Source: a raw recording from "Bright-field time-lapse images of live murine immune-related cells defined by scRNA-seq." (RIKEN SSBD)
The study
The depositors filmed single live mouse cells in bright field (Nikon Ti2-E, 20x objective), then isolated each with an automated cell picker and assigned its type by single-cell RNA sequencing. One set covers three cell lines; the other, including this movie, covers primary peripheral blood mononuclear cells (CD4+ T, CD8+ T and B cells).

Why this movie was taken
It is one of many recordings linking a cell's appearance over time to its sequenced type, and was not chosen for a particular event. It shows one primary CD4+ T cell; genotype is not given and no treatment, stimulus or control is recorded. Medium, temperature and substrate are unknown. There is no reporter: grey levels are optical contrast and depend on focus. Single panel, one focal plane, 30 frames 1 min apart (0 to 29 min), 32 x 32 µm field. Frames of 100 x 100 px were enlarged 4x (0.08 µm per pixel as shown), so fine detail is limited; contrast is fixed and no frames were dropped or averaged. The crop appears re-centred on the cell, so travel across the dish cannot be read.

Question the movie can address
What, if anything, changes in the cell's outline, size, position of features and internal contrast over 29 min?

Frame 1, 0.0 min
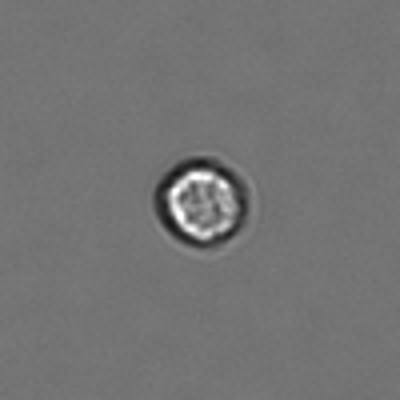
A single mouse CD4+ T cell sits alone and rounded, about 6 to 7.5 µm across depending on where in its dark, refractive rim the edge is placed. That size fits a small, resting lymphocyte rather than an enlarged blast, although the record gives no activation state. In such cells a nucleus of mostly condensed chromatin nearly fills the volume, leaving a thin shell of cytoplasm with a few mitochondria and the centrosome. Beneath the membrane, an actin cortex tied to it by ERM proteins, with myosin II tension, keeps the cell round and supports short microvilli. Chemokine or antigen-receptor signals can loosen this cortex, so the cell polarises with an actin-rich front and a trailing uropod.

Here the outline is nearly circular but slightly angular, with no lamellipodium, uropod or large bleb, so the cell looks unpolarised and probably little spread. The mottled interior probably combines chromatin clumps and overlying organelles, but bright field cannot separate them, and the bright inner ring is largely refraction, not a nuclear envelope. The sharp, continuous rim gives no sign of lysis.

The next 29 minutes test whether this cell holds its shape, polarises, blebs or swells, with no stimulus recorded; migration across the dish cannot be judged.

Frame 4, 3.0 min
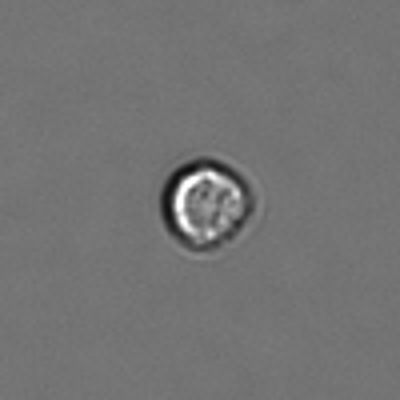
The T cell is reshaping its surface from minute to minute without settling on an axis. Its shallow corners and flattened stretches change place at each one-minute step while its overall size stays about the same. A living cortex could do this, with actin assembly pushing weakly in one place and myosin II tightening another. A loosely attached cell that rolls or turns would also present a changing outline. The interior mottling at 1 min matches that at 0 min best after a turn of about 30°, so some turning probably contributes.

By 3 min one flank has flattened between two blunt corners, and its rim is thinner and slightly notched, while the opposite side stays smoothly curved. Small granular features lie between this flank and a rounder, mottled region that may be the nucleus. The inner ring has been weaker on this side since 0 min, and T and B cells in sister recordings show similar directional shading, so the weak ring need not mean that organelles have gathered there. The notches are new and could be small ruffles or local contraction, though a focus difference could also roughen the edge. One frame of asymmetry is not yet polarity, and no leading edge or uropod has formed.

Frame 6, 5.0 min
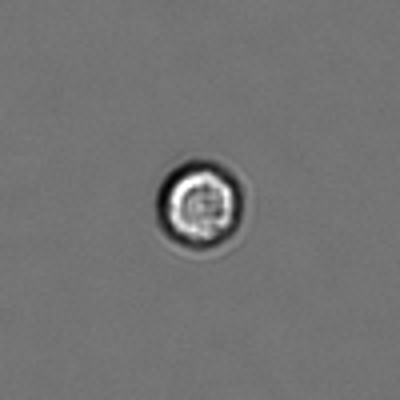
The T cell has rounded up again, so the lopsided shape at 3 min was a passing deformation rather than the start of lasting polarity. Most of the recovery came within one minute: by 4 min the blunt corners had drawn in and the notched flank had smoothed. By 5 min a thick, continuous rim surrounds a nearly round, faintly angular cell. Its width fell from roughly 7.4 to 6.9 µm, which fits retraction of the bulging side and need not mean lost volume.

Myosin II could pull such a weak protrusion back within a minute once local actin assembly stops, restoring even cortical tension. The interior also changed: the granules beside the flank are no longer distinct, and the mottled centre and its bright surround have a different pattern at each time point. Organelles may have shifted, but rolling of the whole cell, or a small focus change, could also turn the flattened side out of view. No bleb, leading edge or uropod has appeared.

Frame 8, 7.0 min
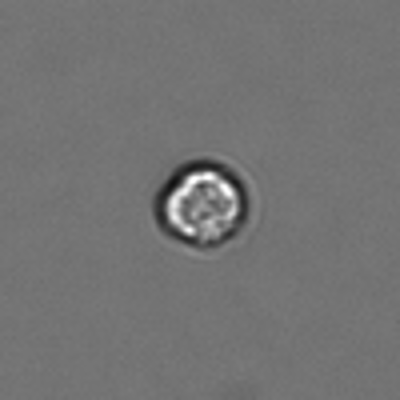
The T cell has deformed again, pushing out one broad, blunt bulge, so the rounding at 5 min was a pause and not a return to a fixed sphere. It was still nearly round at 6 min, and most of the change came in the next minute. Its width is now about 7.5 µm, up from 6.9 µm, with little change in the other direction, which points to a shape change more than swelling.

Shallow flattened stretches border the bulge, and its thick rim and inner ring bend with it. This fits a local imbalance between cortical tension and actin-driven or pressure-driven pushing better than a thin lamellipodium or a narrow-necked bleb. The interior mottling kept its arrangement from 5 to 6 min and roughly to 7 min, so a large roll is unlikely, though slight tilting could contribute.

A granular patch interrupts the inner ring on a different flank. It lies on the side where the ring is weaker in every frame so far, an optical shading shared with other cells in these recordings, so its place says little about whether the cell turned. It may still be organelle-rich cytoplasm beside the nucleus, or surface folds, seen more easily where the ring is weak. With a second transient-looking bulge, the cell seems mechanically active but not yet polarised.

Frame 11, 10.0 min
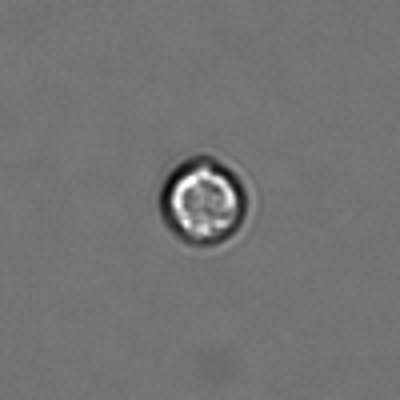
The T cell has withdrawn its broad bulge and raised a much smaller peak elsewhere, so its surface activity still moves around without fixing a front. The bulge was gone by 8 min, when another flank flattened beneath a thin rim with granules beside it. That flank had rounded out by 9 min as a blunt corner appeared, and by 10 min the corner had sharpened into a peak under 1 µm tall. Width is back to about 7.0 µm with length little changed, again retraction more than volume loss.

The inner bright ring runs up into the peak, which suggests that cytoplasm fills it. A local actin push or a small bleb where membrane loosened from the cortex could both do this.

The granular zone lies roughly opposite the peak, but it falls on the side where the ring is always weaker, so this is probably coincidence and not a cell axis. Within that side the granules shift at each step, so organelles or surface folds may be moving, or the cell may be rocking slightly.

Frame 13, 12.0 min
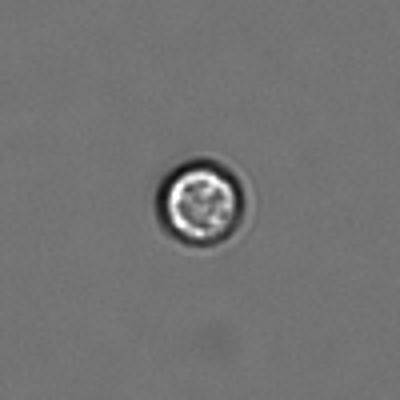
The T cell has taken back its small peak and rounded up for the third time, so this protrusion also failed to become a front. By 11 min the peak was gone and its side had become a flat stretch between two blunt corners. By 12 min those corners had softened too, leaving a nearly circular outline with one shallow flattened stretch elsewhere. Length fell from about 7.4 to 7.1 µm while width stayed near 7.0 µm, as expected from losing the peak alone.

Withdrawal within a minute fits a small bleb whose cortex rebuilt and contracted, or an actin bump that lost its support. Blebs in other cells typically expand for 10 to 30 s and retract over 1 to 2 min (PMC4632591), so one-minute sampling cannot separate these. The interior mottling kept its arrangement from 10 to 11 min, so the peak was probably drawn in where it stood and not merely rolled out of view.

By 12 min that mottling has changed, and the inner ring is more continuous, with a small granular break left on its weaker side. Organelles may have shifted, or the cell may have turned in this second minute. The recurring rounding suggests that cortical tension still outweighs each local push.

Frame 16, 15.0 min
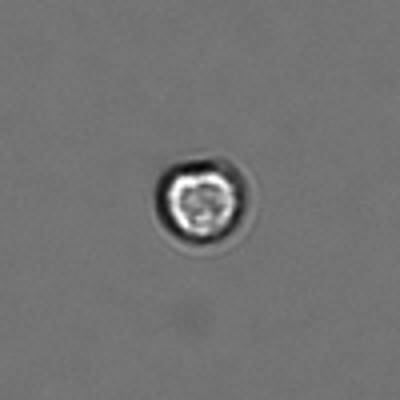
The T cell has started another local deformation, and this one looks different: one flank has dented inward beside a low, pale shoulder. At 13 min there was only a blunt corner, and by 14 min the cell was a slight oval, about 7.3 by 6.9 µm, with no dent, so the dent and shoulder formed within the last minute on a different side. The cell's size barely changed.

The inner ring folds inward at the dent but does not follow the shoulder outward, as it did into the 10 min peak. The shoulder may therefore be thin or organelle-poor cytoplasm, such as a small bleb pushed out by pressure or a ruffle built by actin, with local myosin II contraction perhaps making the dent. The interior mottling kept its arrangement from 14 to 15 min, so the cell reshaped that flank and did not simply roll an old fold into view. The shoulder is not yet a front.

The granular break shifted along the weaker side of the ring from 12 to 14 min and is now less distinct, with bright patches nearby. If it is one structure, slow rocking or gradual organelle movement could carry it, but the uneven shading makes it an unreliable landmark.

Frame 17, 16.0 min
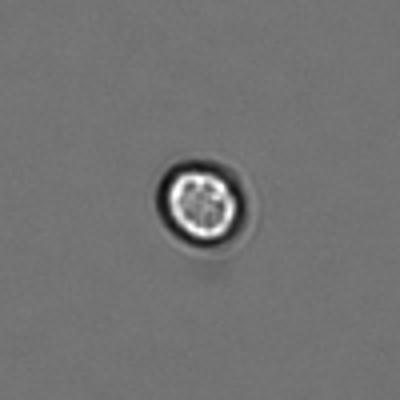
The T cell has largely undone the dent and shoulder within a minute, so this deformation was as short-lived as the earlier ones. The inward fold of the inner ring has opened out and the rim there is thick and smooth again. Only a faint, shallow remnant marks the shoulder's flank, where the rim is slightly flattened and the inner ring now steps inward. The shoulder was probably a small bleb or ruffle being drawn back as actin and myosin II re-tensioned the cortex beneath it, though a fold tilting out of focus is still possible.

The cell is now mildly oval, at about the same overall size, with no sign of swelling. One slightly longer axis in a single frame is not polarity, and neither end has a protruding front or a uropod.

The bright patches and weak inner ring on the flank opposite the dent have given way to a continuous ring. Organelles may have moved, but a roll or tilt of the cell would alter both sides together, as seen here.

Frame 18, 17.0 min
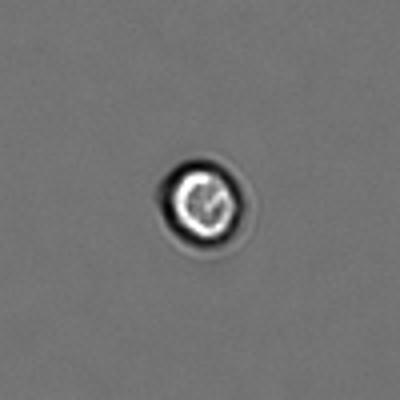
The T cell has finished smoothing out the old shoulder and is starting a new, very small protrusion on nearly the opposite side. The flank that carried the dent now has an even outer rim, while a low, pale corner softens the rim across the cell. Like the earlier shoulder, this corner is not followed by the inner ring, so it is probably a thin ruffle or small bleb holding little organelle-rich cytoplasm. The cell's overall size is about the same.

The larger change is inside. Where the inner ring stepped inward at 16 min, it is now weak, and a bright streak about 2 µm long runs from that flank toward the cell centre. The dent may have left a fold in the surface, or it may mark a cleft in the nucleus, which is common in lymphocytes. Rolling could also bring the old dent over the face of the cell. If so, the 16 min recovery was partly a change of view rather than retraction alone.

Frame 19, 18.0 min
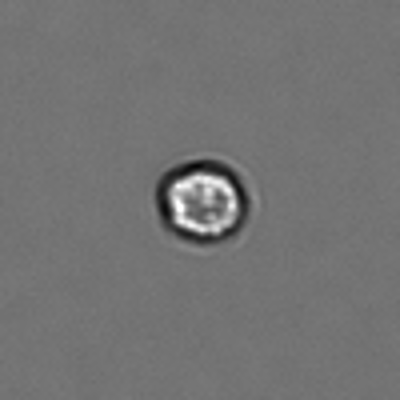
The T cell now shows a broad, blunt bulge where it had only a tiny corner at 17 min, either a protrusion caught growing over two frames or an oval cell that has turned. A rounded shoulder fills that flank beside a newly flattened stretch. The cell was already oval at 17 min, and at 18 min it is about as elongated, with a long axis of about 7.6 µm lying some 40 to 45° from its earlier direction. If the cortex yielded or actin pushed there, cytoplasm flowed into the bulge, and the inner ring does extend into it. If the cell pivoted, one end of the old oval now faces that way. The outline fits a turn well; the interior fits it only loosely. Projected area rose by under 5%, so swelling is unlikely.

The inner ring is thinner, more angular and beaded, perhaps from uneven cortical tension or small surface folds, though a focus shift could contribute. The long streak has given way to a shorter bright patch that lies about where the streak would be after the same turn, beside a separate spot. The patch may therefore be the same fold or nuclear cleft carried round, partly remodelled. One bulge still does not establish polarity.

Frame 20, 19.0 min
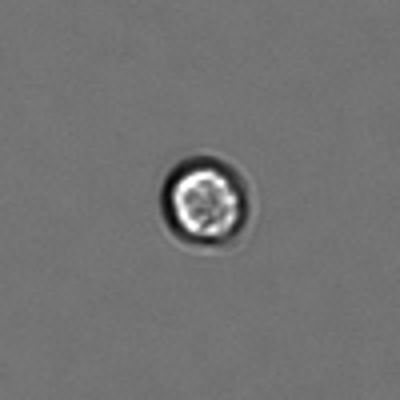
The T cell has lost the broad bulge within a minute, so even the protrusion that seemed to grow over two frames failed to become a front. That flank is now smoothly curved under a thick, even rim. The cell is still oval, about 7.4 by 6.8 µm, but its long axis has swung back by about 40° to near its 17 min direction. Either the cortex re-tensioned, with myosin II the probable driver, and moved cytoplasm out of the bulge, or the cell pivoted one way and back. Projected area hardly changed, so the cell did not shrink.

Irregularity has shifted to the opposite flank, where the inner ring is broken into beads and steps inward beside a softer, paler rim. The membrane there may be starting a ruffle or small bleb, or carrying shallow folds, but no clear protrusion stands out.

The central bright patch and separate spot have been replaced by finer mottling with short streaks near one end. Because both flanks and the interior changed together, and the interior does not match well at any in-plane angle, rolling remains a serious alternative to local retraction.

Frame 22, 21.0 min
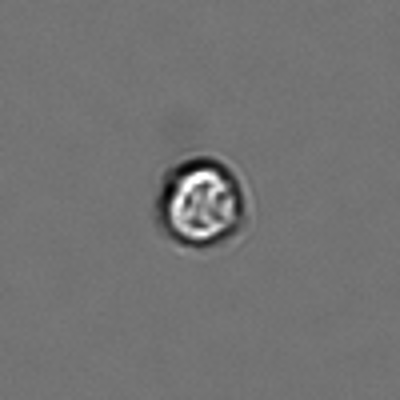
The T cell smoothed its surface and then roughened it again on another side, so the irregular flank at 19 min did not grow into a protrusion. By 20 min its beads had merged into a continuous, angular inner ring under an even rim, and the cell was slightly narrower, about 6.5 µm against 6.9 µm. Cortical tension probably pulled the small folds flat.

By 21 min width is back near 6.9 µm with length almost unchanged. The opposite flank now carries small, pale fringes, and its dark rim is notched between them. The inner ring does not follow these fringes outward, so they are probably actin ruffles or tiny blebs with few organelles, finer than the earlier broad bulges.

Across the cell, the inner ring is interrupted above a blunt corner and flattened stretch, and coarse streaks and dark spots replace the finer mottling inside. Organelles or surface folds may have shifted, but such a widespread one-minute change also fits rolling or a focus shift. Ruffling on one flank is not yet a leading edge.

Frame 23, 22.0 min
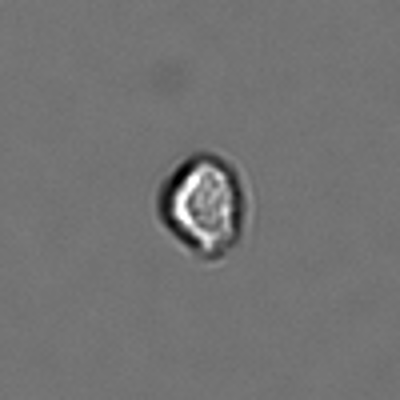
The T cell has stretched along one axis, its most elongated shape in this series: length rose from about 7.3 to 8.5 µm within a minute while width slipped from 6.9 to about 6.7 µm. A narrower outline argues against simple swelling. Cortical contraction along the flanks could have squeezed cytoplasm toward the ends, or actin assembly could have pushed one end out.

That end now carries a small, irregular tip with a paler, broken rim. The bright inner ring sends a short streak into the tip, as at the 10 min peak, so cytoplasm probably fills at least its base. The tip could be a bleb, an early front or a uropod-like tail, and one frame cannot tell which.

The fringes seen at 21 min are gone, and their flank is smooth, with two straighter stretches meeting at a blunt corner. The coarse streaks have given way to an oval, finely mottled region, perhaps the nucleus lying along the new axis. A tilted cell could also look longer, so lasting polarity remains unproven.

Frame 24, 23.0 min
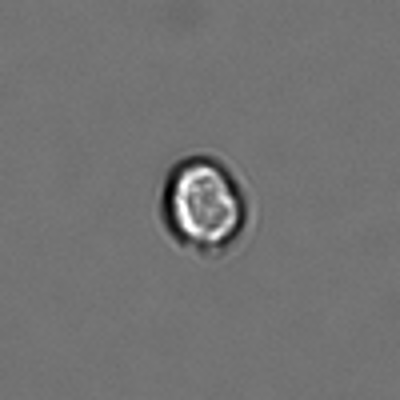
The T cell has pulled most of its tip back within a minute, so the stretch at 22 min was another brief deformation. Its body shortened from about 8.5 to 7.6 µm, or near 8 µm if the faint fringe is included, while its width stayed about 6.7 µm. The tip probably held little volume, or the cell thickened out of the focal plane.

The inner ring no longer sends a streak into the tip and now closes almost completely across its base, as expected if cytoplasm drained back while the cortex contracted there, probably through myosin II. A low, pale fringe with small dark points remains outside, perhaps collapsing ruffles, tiny blebs or membrane folds left by retraction.

Irregularity at the same end for two frames argues against a large roll, though a tilt could still shorten the outline. The blunt corner on one flank has rounded, and the opposite flank's inner ring now steps inward, perhaps from local contraction or a fold. A uropod or stable front now looks less likely.

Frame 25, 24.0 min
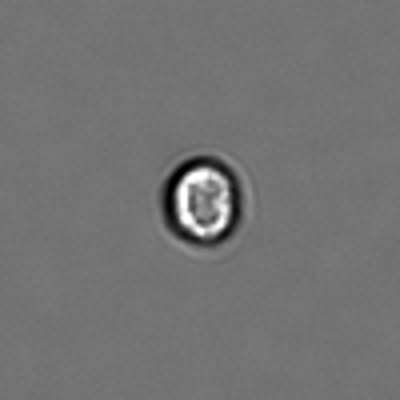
The T cell has cleared the last of its tip and closed a smooth surface over that end, completing the retraction that began after 22 min. The pale fringe and its dark points are gone, replaced by a continuous rim with only a shallow angle. Collapsed ruffles or tiny blebs were probably drawn back into the cortex as actin and myosin II re-tensioned it, although loose folds could also have tilted out of view.

The cell is now a compact oval, still elongated in nearly the same direction as at 22 min, with length down from about 7.6 to 7.3 µm and width from about 6.7 to 6.3 µm. Because both fell slightly while the rim and inner ring grew bolder, the cell may have become taller along the viewing axis; a small focus change could do the same, so volume loss is not shown.

The inward step of the inner ring remains on the same flank, now broken into beads, and has shifted slightly around the edge. The interior mottling matches that of 23 min after a turn of about 25° in the same direction. The cell therefore probably swivelled a little in the viewing plane, carrying the fold and interior together, and did not roll over. No front or uropod remains.

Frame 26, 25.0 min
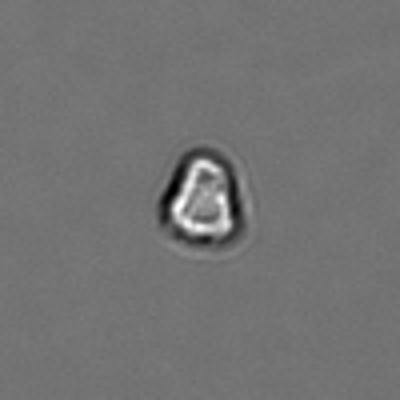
The T cell has abandoned its compact oval within a minute for a wedge, its most clearly front-to-back asymmetric outline so far, though one frame does not make it polarity. It now narrows to a rounded end and widens to a base with two blunt corners, joined by nearly straight flanks. The long axis points almost as it has since 22 min, and the base lies at the end that carried the irregular tip at 22 and 23 min, so that end has become active again after smoothing at 24 min. Cortical contraction along the flanks could have pushed cytoplasm into the base, where the inner ring extends into both corners. The base's dark rim is broken and paler near the corners, perhaps from small ruffles or blebs; no broad lamellipodium shows.

Length rose from about 7.3 to 8.2 µm and width from about 6.3 to 6.9 µm, while the inner ring became thinner and dimmer. This reverses the 24 min change, so the cell may have flattened along the viewing axis rather than swollen, though focus could contribute.

The inner ring is still disrupted on the same flank, now by a gap above a bright spot, which weakly argues against a large roll.

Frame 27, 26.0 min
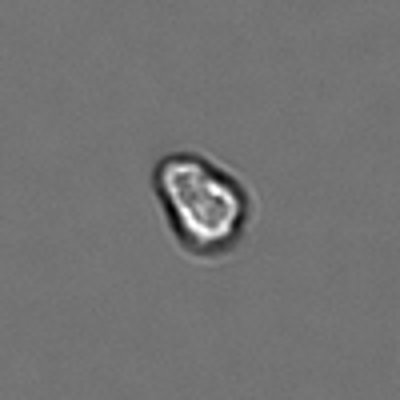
The T cell has kept its wedge-like asymmetry for a second minute while becoming a longer, slightly waisted oval, its most elongated shape so far, so this shape has not rounded up at once as most earlier deformations did. Along its own axis the cell lengthened from about 8.2 to 9.0 µm, while its greatest width fell only from about 6.9 to 6.4 µm. It probably shifted volume along its axis, with actomyosin tension squeezing the flanks. Its projected area is about 17% larger than at 24 min, so it has perhaps also flattened.

The whole outline has turned by about 45 to 50° in the viewing plane, and the interior mottling matches that of 25 min after the same turn. The inner-ring gap and its neighbouring bright spot moved the same way, by at least 30°. The cell therefore probably pivoted as a body, which fits weak or small attachment, rather than building a new axis, though remodelling also occurred. One flank now dips inward at the gap, perhaps at a local band of contraction or an existing fold.

The base has lost its blunt corners and broken rim, leaving a rounded end with a softer rim and a small inner-ring point. This could be a weak bleb or ruffle, or sloping membrane out of focus. The persistence hints at polarisation, but neither end is a clear front or uropod.

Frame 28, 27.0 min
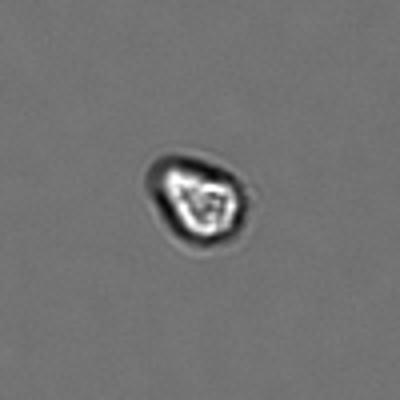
The T cell has kept its wedge for a third minute, but the soft, active-looking end has switched, so the long axis is lasting better than any single front. The broad base, softly rimmed at 26 min, has drawn in under a sharper, slightly angular edge. The narrow end now carries a low, pale cap about 1 µm deep, and the inner ring tapers to a bright point without following it outward. The cap is probably a small bleb or ruffle holding few organelles, while actomyosin tension perhaps pulled the base in. A see-saw tilt could also blur first one end and then the other.

The outline is otherwise nearly the same, turned by roughly another 10° in the direction of the 26 min pivot, so the cell is probably still swivelling. Length has eased from about 9.0 to 8.7 µm and the greatest width is unchanged. The inner-ring gap has narrowed to a step on the same flank, and its waist has filled out, so the dip there was more likely a passing fold or contraction than a stable constriction. Coarser dark spots now lie in the broad half, perhaps organelles or folds. A uropod or lamellipodium is still not evident.

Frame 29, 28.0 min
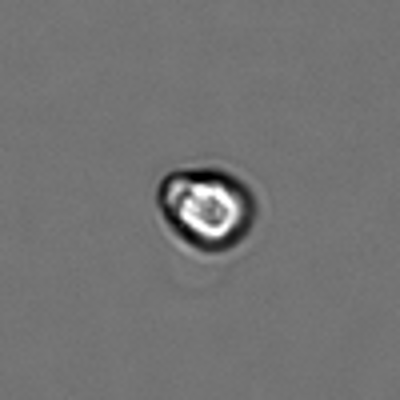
The T cell keeps its wedge for a fourth minute, turning a further 10 to 15° the same way, and its narrow end now looks like a separate, rounded lobe. The pale cap of 27 min has gained a sharp, dark rim and a bright pocket inside, cut off from the main inner ring by a dark, curved band, with a shallow dip on the adjoining flank. Cytoplasm has probably filled a bleb, with the band marking cortex or a contracted neck at its base, though a surface fold or the nuclear edge could look similar. If so, calling the cap organelle-poor was premature, because blur may have hidden its contents.

The cell has shortened from about 8.7 to 8.0 µm, with a bolder, more compact inner ring, so the body may have contracted and thickened. The broad end has meanwhile turned softer and greyer as the narrow end sharpened, which strengthens the see-saw tilt explanation.

A very faint, rounded veil, about 4 µm wide and reaching about 2 µm out, borders one flank away from the lobe. It could be a thin membrane sheet pushed out by actin close to the substrate, or out-of-focus material. In one frame it does not establish a lamellipodium.

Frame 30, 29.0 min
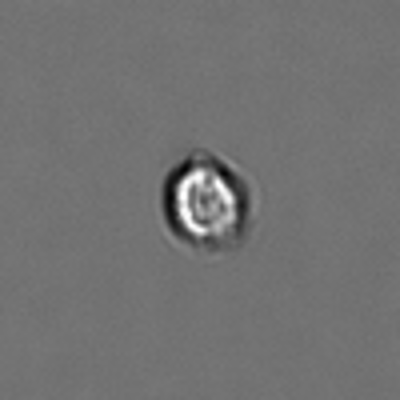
The T cell has lost most of its rounded lobe within a minute and ends the movie with a small, pale cap, about 1 µm tall and under 2 µm wide. The cap and the soft, opposite end both lie roughly 45 to 55° from their 28 min counterparts, back against the direction in which the cell turned from 25 to 28 min. The long axis now points closer to its 25 min direction. The cell may have swung back as a body while a bleb shrank and its cortex contracted, but the interior mottling does not match after that turn as it did at 26 min. A new bleb beside a fully retracted lobe, with a rebuilt axis, would look much the same.

At the opposite end the dark rim is broken and grey and the inner ring gives way to pale mottling, perhaps from ruffling, small blebs or sloping, defocused membrane. With both ends soft at once, simple see-saw tilting explains less here. The faint veil of 28 min is gone, so it was no lasting lamellipodium.

The cell has stayed longer than wide for five minutes, about 8.8 µm including the cap. Over 29 minutes the cell kept deforming and recovering without sustained swelling, evident lysis or a stable front or uropod.

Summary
A small CD4+ T cell keeps its shape through a balance: a membrane-linked actin cortex under myosin II tension resists internal pressure and local actin pushing. These molecules are inferred, since nothing is labelled. In this cell the balance was repeatedly disturbed and restored. It began rounded (0 min), then flattened one flank (3 min), bulged (7 min), raised a small peak (10 min) and dented inward (15 min), recovering within one or two minutes each time and nearly circular again at 12 min. A bulge at 18 min, gone by 19 min, may have been a protrusion or an oval cell turning and turning back.

Later shapes were more elongated. The cell stretched to about 8.6 µm with an irregular tip (22 min) and retracted to a compact oval (24 min), keeping nearly the same long axis. It then became a wedge (25 min), with its broad base where the tip had been, and reached about 9.0 µm at 26 min. From 25 to 28 min it turned by about 60° in the viewing plane. Its narrow end formed a probable bleb (27 to 28 min), leaving a small cap at 29 min, when the axis lay closer to its earlier direction. Cortical tension probably drove the recoveries. Rolling or focus shifts could explain part of the change, but the interior kept its arrangement while the 10 min peak was lost and the 15 min dent formed, so those two were probably real local deformations.

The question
The movie answers the question partly. Outline clearly changed: the nearly round cell at 0 and 12 min became an oval at 24 min and a capped, asymmetric cell at 29 min, with shorter-lived bulges and dents at 7, 10, 15, 18 and 22 min. The ratio of long to short axis rose from about 1.04 on average up to 13 min, to about 1.1 from 14 to 20 min, and to between 1.1 and 1.4 from 22 min. Along its own axis the cell measured from about 7.1 to 9.0 µm. Projected area fluctuated and averaged only about 5% more in the last eight minutes than in the first fourteen, with no sustained swelling or shrinkage; volume cannot be measured in one plane. Internal contrast and feature positions also changed at most steps. Part of the pattern is optical: the inner ring was usually weaker on one fixed side, as in other T and B cells of these recordings, so a broken ring there does not show where organelles lie. Organelle movement cannot be fully separated from rotation or focus. No stable front or uropod formed, and migration across the dish cannot be judged.

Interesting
1. The T cell's elongation lasted longer near the end: most early deformations reversed within one or two minutes, whereas the cell was elongated at 22 and 23 min and from 25 to 29 min. This could be early polarisation, or a tilted cell. Human naive T cells given serum can polarise for only a few minutes without travelling (PMC10562802), so a brief episode need not lead to migration; no stimulus is recorded here. Confidence is low, with one cell and a movie that stops there. Longer 3D imaging with F-actin and myosin II reporters, with and without chemokine, would test it.

2. Protrusions came in two appearances: some were entered by the inner ring (10, 22 and perhaps 18 min), while others were pale and were not (15, 21, 29 min). They could be cytoplasm-filled bulges and thin ruffles or young blebs. A faint veil at 28 min resembles one that grew into a lobe in another CD4+ T cell of the collection, but it was gone a minute later. Confidence is low to moderate, because the 27 min cap looked filled a minute later. Second-scale imaging of membrane and actin, with myosin II or Arp2/3 inhibition, could separate them.

3. The T cell probably pivoted as a whole by about 45 to 50° between 25 and 26 min, because outline and interior turned together, which suggests weak or small attachment. Confidence is moderate to high for that step and low for the apparent swing back at 29 min, where the interior did not match. Tracking a nuclear dye and surface-bound beads in 3D, on adhesive and non-adhesive substrates, would test it.

